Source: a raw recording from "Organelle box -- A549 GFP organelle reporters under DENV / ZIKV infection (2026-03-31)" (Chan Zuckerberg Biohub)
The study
Live A549 human lung adenocarcinoma cells, each well carrying one GFP-tagged organelle marker, are filmed in 3D every 6 h on a spinning-disk confocal, either uninfected (two wells) or infected with Dengue or Zika virus. The collection lets organelles and cell shape be compared across these conditions.

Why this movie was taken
It is one of 17 uninfected control fields for this marker (wells A3 and B3); this one is from well B3. No virus was added here. Two grey panels show the same field. Left: GFP-tagged EEA1, a marker for early endosomes, as a maximum projection that may not span the cells' whole depth, reduced in size and shown with gamma 0.7 and fixed contrast; the brightest parts can saturate. Right: label-free phase, one plane, reconstructed from brightfield. Scale 0.352 µm per pixel. There are only 4 frames, at 0, 6, 12 and 18 h after the first frame, so cells can move, divide or detach unseen between frames. Bleaching, drift and focus are not corrected. Fields of one well may overlap and are not independent replicates. The field was not chosen for what it shows and may be uneventful.

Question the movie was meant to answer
In uninfected cells, how do the EEA1 signal and the cells' number, shape and arrangement compare across 18 h, as a reference for the infected wells?

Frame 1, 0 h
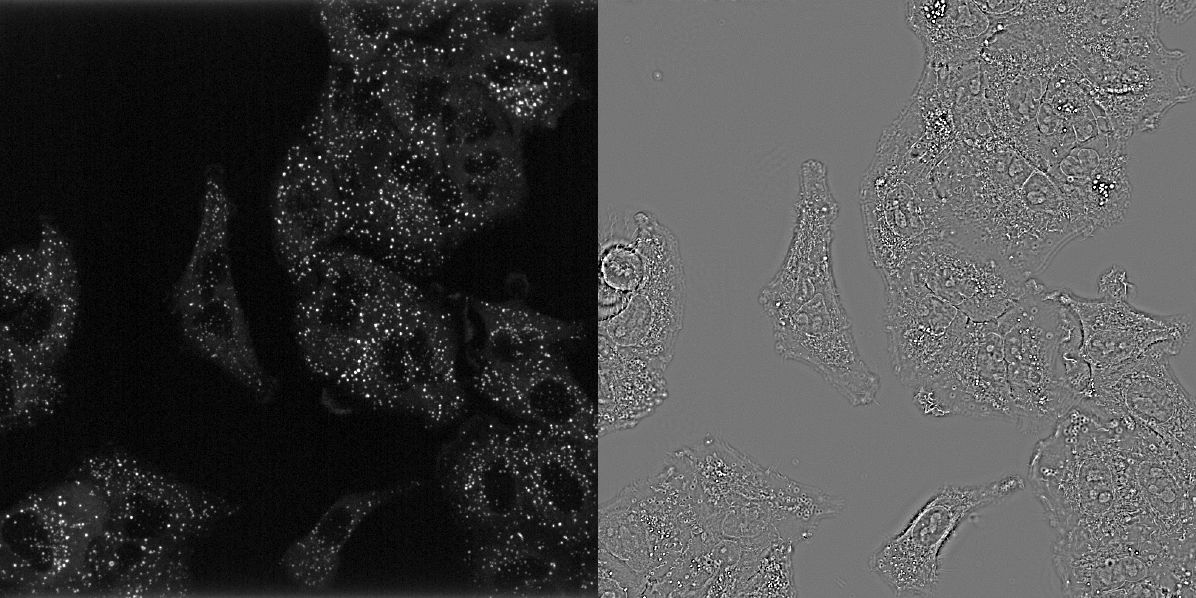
These A549 lung carcinoma cells are sorting newly internalised cargo through hundreds of early endosomes, which GFP-EEA1 marks as discrete puncta scattered through the cytoplasm. From other work, EEA1 is a long coiled-coil tether that docks on membranes carrying active Rab5 and the lipid PI3P, capturing incoming vesicles so that they fuse. Cargo is then recycled to the surface or sent on towards lysosomes. The faint haze between puncta is probably the cytosolic EEA1 pool that exchanges with these membranes, and the nuclei stand out as dark ovals that largely exclude it.

The cells grow as epithelial islands with free, cell-less substrate between them. Phase shows flat, closely apposed cells with clear nuclei and nucleoli, while two elongated cells lie outside the islands, probably migratory. Puncta number and brightness differ between neighbours: one cell at the upper island's edge has mostly haze and few endosomes, perhaps reflecting different expression or depth. A round, refractile body on the left-hand island could be a mitotic or dying cell, or something floating.

Dengue and Zika enter through endosomes, so this uninfected field sets the baseline for endosome abundance and distribution, and for growth and shape, over 18 h. At the start the population looks healthy and subconfluent.

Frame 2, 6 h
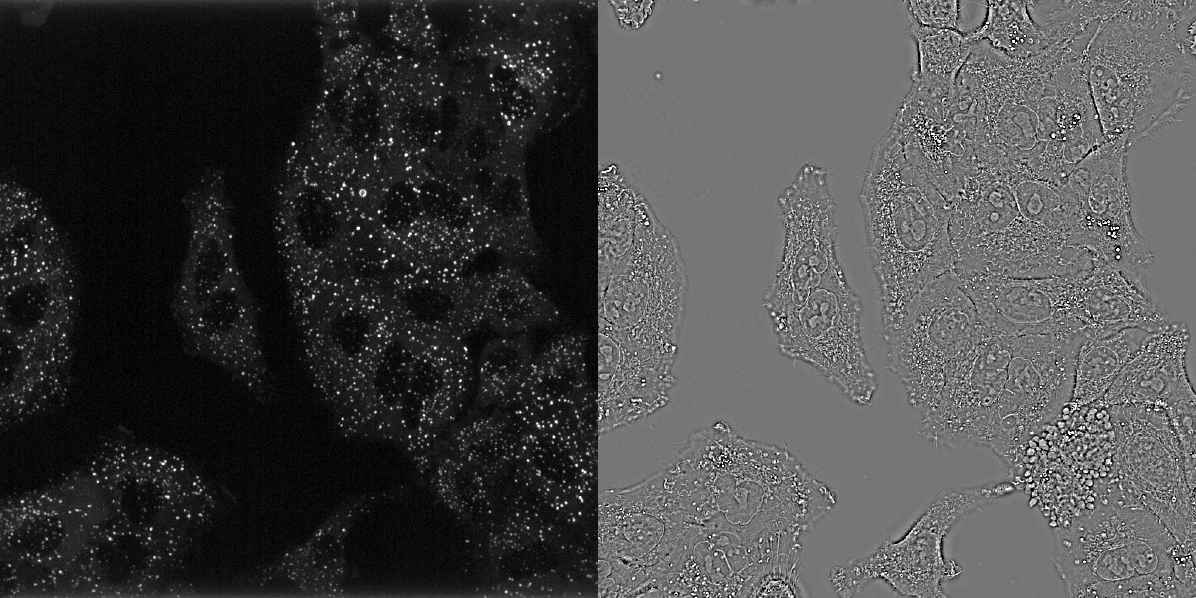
The epithelial island has become more continuous: cells have spread or moved into the cleft that separated its upper and lower parts, leaving only small gaps, and cell cover has risen from about 54% to 60% of the field. Cell crawling probably drives this, perhaps with unseen divisions. Two compact, steep-sided cells now sit at the upper end of the main island where cells were flat before, possibly recent daughters or contracted neighbours. The lower solitary cell has broadened, and its process reaches the island. The upper one stays isolated and keeps the two nuclei it already had at the start, so it may be binucleate.

At the lower island, a two-lobed body has become fringed with round blebs, each about 2 µm across. Early endosomes still scatter through each lobe around a dark nuclear area, while the blebs themselves hold few, so this is more likely a pair of living, blebbing cells than one that has fragmented. In other work, blebs form during spreading, cytokinesis and apoptosis (PMC6391022). The pairing would suit freshly divided daughters, but early apoptosis, or a dying cell lying over intact ones, is not excluded. The refractile body on the left island is gone, its identity unresolved.

Early endosomes remain plentiful, at about 69 puncta per 1,000 µm² of cell in both frames, some gathered beside a pair of nuclei. EEA1 outlines one ring about 2 µm across, probably a fused endosome or macropinosome. Puncta are typically about a tenth dimmer, a change small enough for bleaching or focus to explain. The endosome-poor edge region persists.

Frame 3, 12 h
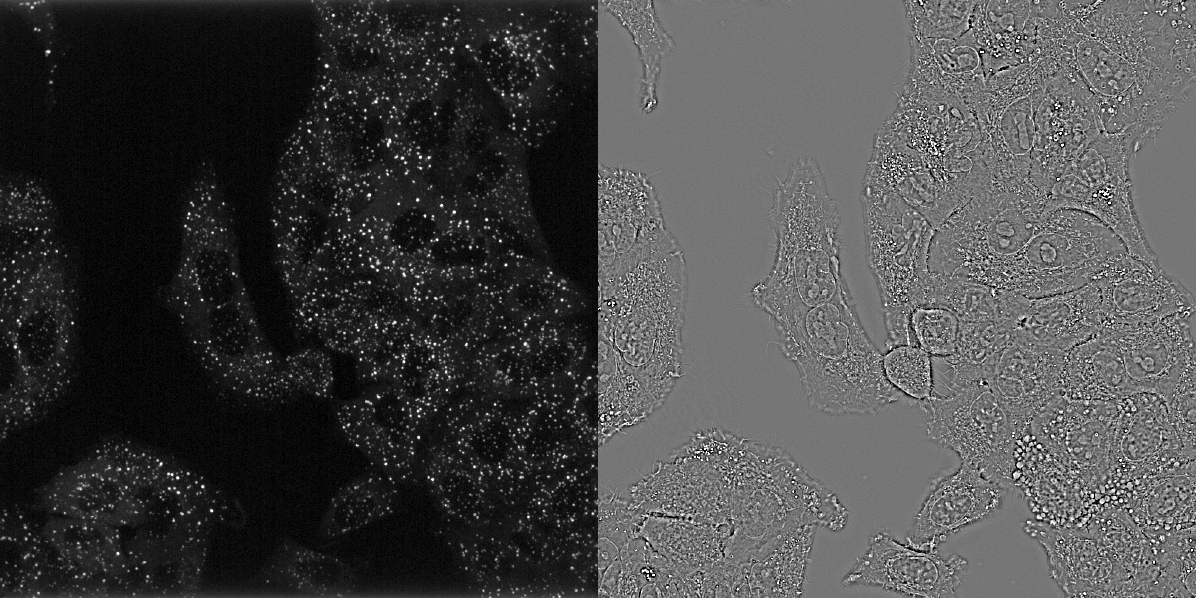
The population is growing and closing ranks, with cells now covering about 65% of the field. Two compact, sharply bordered cells sit together at the island's edge, probably daughters re-spreading after division, though they could be rounded neighbours. The compact pair seen earlier at the upper end of the main island has given way to flat, nucleated cells, so this shape is short-lived, and another sharply outlined cell has appeared in the lower-left island. Where one lower solitary cell lay, there are two smaller nucleated cells, one touching the island. Division is likely, but arrival of another cell remains possible. The gaps left inside the island have closed.

The upper solitary cell has spread towards the island and now meets one of the compact cells. Its two nuclei persist without a visible boundary between them, favouring binucleate over recently divided.

At the blebbing site, one of the two lobes has given way to a flat cell with a clear nucleus and nucleoli. The other is still densely fringed with blebs, yet endosomes surround its nuclear area. Six hours on, this fits living cells settling and spreading better than a corpse breaking up, although without a death reporter, debris shed onto neighbours cannot be ruled out.

EEA1 remains punctate, including in the compact cells, at about 75 puncta per 1,000 µm² of cell, so early endosomes persist through this remodelling. The ring is no longer visible; it may have matured, fragmented or moved. Unequal labelling between cells persists.

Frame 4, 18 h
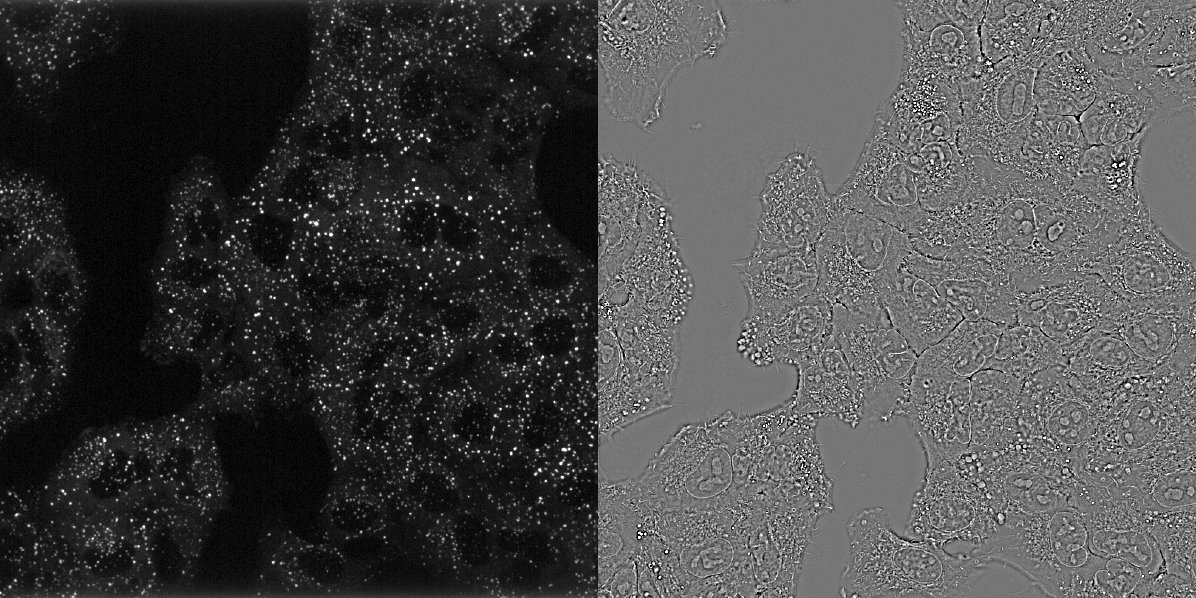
The islands are knitting into a more continuous sheet, now covering about 76% of the field, probably through crawling, spreading and some unseen division. Main-island cells have closed the cleft beside the formerly solitary cell, and a thin cellular bridge now reaches the lower-left island. A cell that had reached into the field as a narrow tip now spreads as a broad, flat sheet. The two compact cells are no longer distinguishable; flat, nucleated cells occupy their place, consistent with daughters re-spreading. At least three nuclei now line the formerly solitary cell's position, so the binucleate reading is less secure: division, neighbours moving in or a missed boundary could explain them.

At the earlier blebbing site, both places now hold flat cells with clear nuclei, nucleoli and scattered endosomes, and only a few round bodies remain. This favours blebbing that subsided in surviving cells over a death followed by clearance, though the cells were not followed between frames. A new cluster of similar round bodies fringes the advancing margin beside an intact nucleus, and a row of them lines the left island's edge, so margin blebbing is probably recurrent here rather than a sign of death.

EEA1 remains punctate, at about 73 puncta per 1,000 µm² of cell against 69 at the start, with cell-to-cell differences and no wholesale endosome clustering or loss. The uninfected baseline is thus growing contact between cells, transient rounding and blebbing, and persistent early endosomes; four frames cannot resolve endosome traffic.

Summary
A549 cells grow as flat epithelial islands and sort internalised cargo through early endosomes, where, from other work, EEA1 recognises Rab5 and PI3P and tethers vesicles so that they fuse (PMC7194439). At 0 h, EEA1 marked many scattered endosomes, and gaps and solitary elongated cells separated the islands. By 6 h, cells had filled most of a cleft in the main island, a compact pair had appeared at its upper end, and a two-lobed body at the lower island was fringed with blebs but kept endosomes around its nuclear areas. At 12 h, another compact pair at the island edge suggested a recent division, a formerly solitary cell touched one of them, and one of the two blebbing lobes had given way to a flat nucleated cell. By 18 h, flat nucleated cells occupied both sites, and a thin bridge joined the main and lower-left islands. Crawling, spreading and unseen division probably drove this closure. Early endosomes stayed punctate throughout, so remodelling did not visibly disperse EEA1 or collapse the endosomes into one cluster.

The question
This movie answers the question partly. Cells covered about 54% of the field at 0 h and 76% at 18 h, and nuclei rose from roughly 35 to 50 by an approximate count, though migration across the field edge prevents equating this with division. EEA1 puncta kept pace: 69, 69, 75 and 73 per 1,000 µm² of cell at 0, 6, 12 and 18 h, with strong differences between cells. Their typical brightness fell by about a tenth by 6 h and then held, so there is no sign of progressive bleaching or endosome loss. Three other uninfected fields, two of them from the second well, behaved similarly, with cover rising to 68–75% and 65–75 puncta per 1,000 µm² at 18 h. Most cells stayed flat, but compact pairs and bleb-fringed cells came and went, so such shapes need not indicate infection or death. These counts come from a reduced projection of possibly incomplete depth, so they serve for comparison between fields, not as absolute endosome numbers.

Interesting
Two neighbouring bleb-fringed cells at 6 h kept endosomes and nuclear areas, and flat nucleated cells lay there by 18 h. They may be daughters blebbing as they re-spread after division, since blebs accompany cytokinesis and spreading as well as apoptosis (PMC6391022). Survival is fairly likely; their birth by division is a guess, and a dying cell lying over intact ones is not excluded. Minute-scale imaging with nuclear and membrane labels and a caspase reporter would test it.

One EEA1-outlined ring about 2 µm across appeared only at 6 h. It could be a macropinosome or an enlarged fused endosome. The ring is clear, its origin uncertain. Fluorescent dextran uptake with fast imaging, with and without a macropinocytosis inhibitor, would distinguish these.

A formerly solitary cell showed two nuclei without a visible boundary from 0 to 12 h, then at least three nuclei lined its position at 18 h as it joined the island. It might have been binucleate and divided, or neighbours might have moved in. Confidence is low. Membrane and nuclear labels imaged every 10 minutes would establish the lineage.

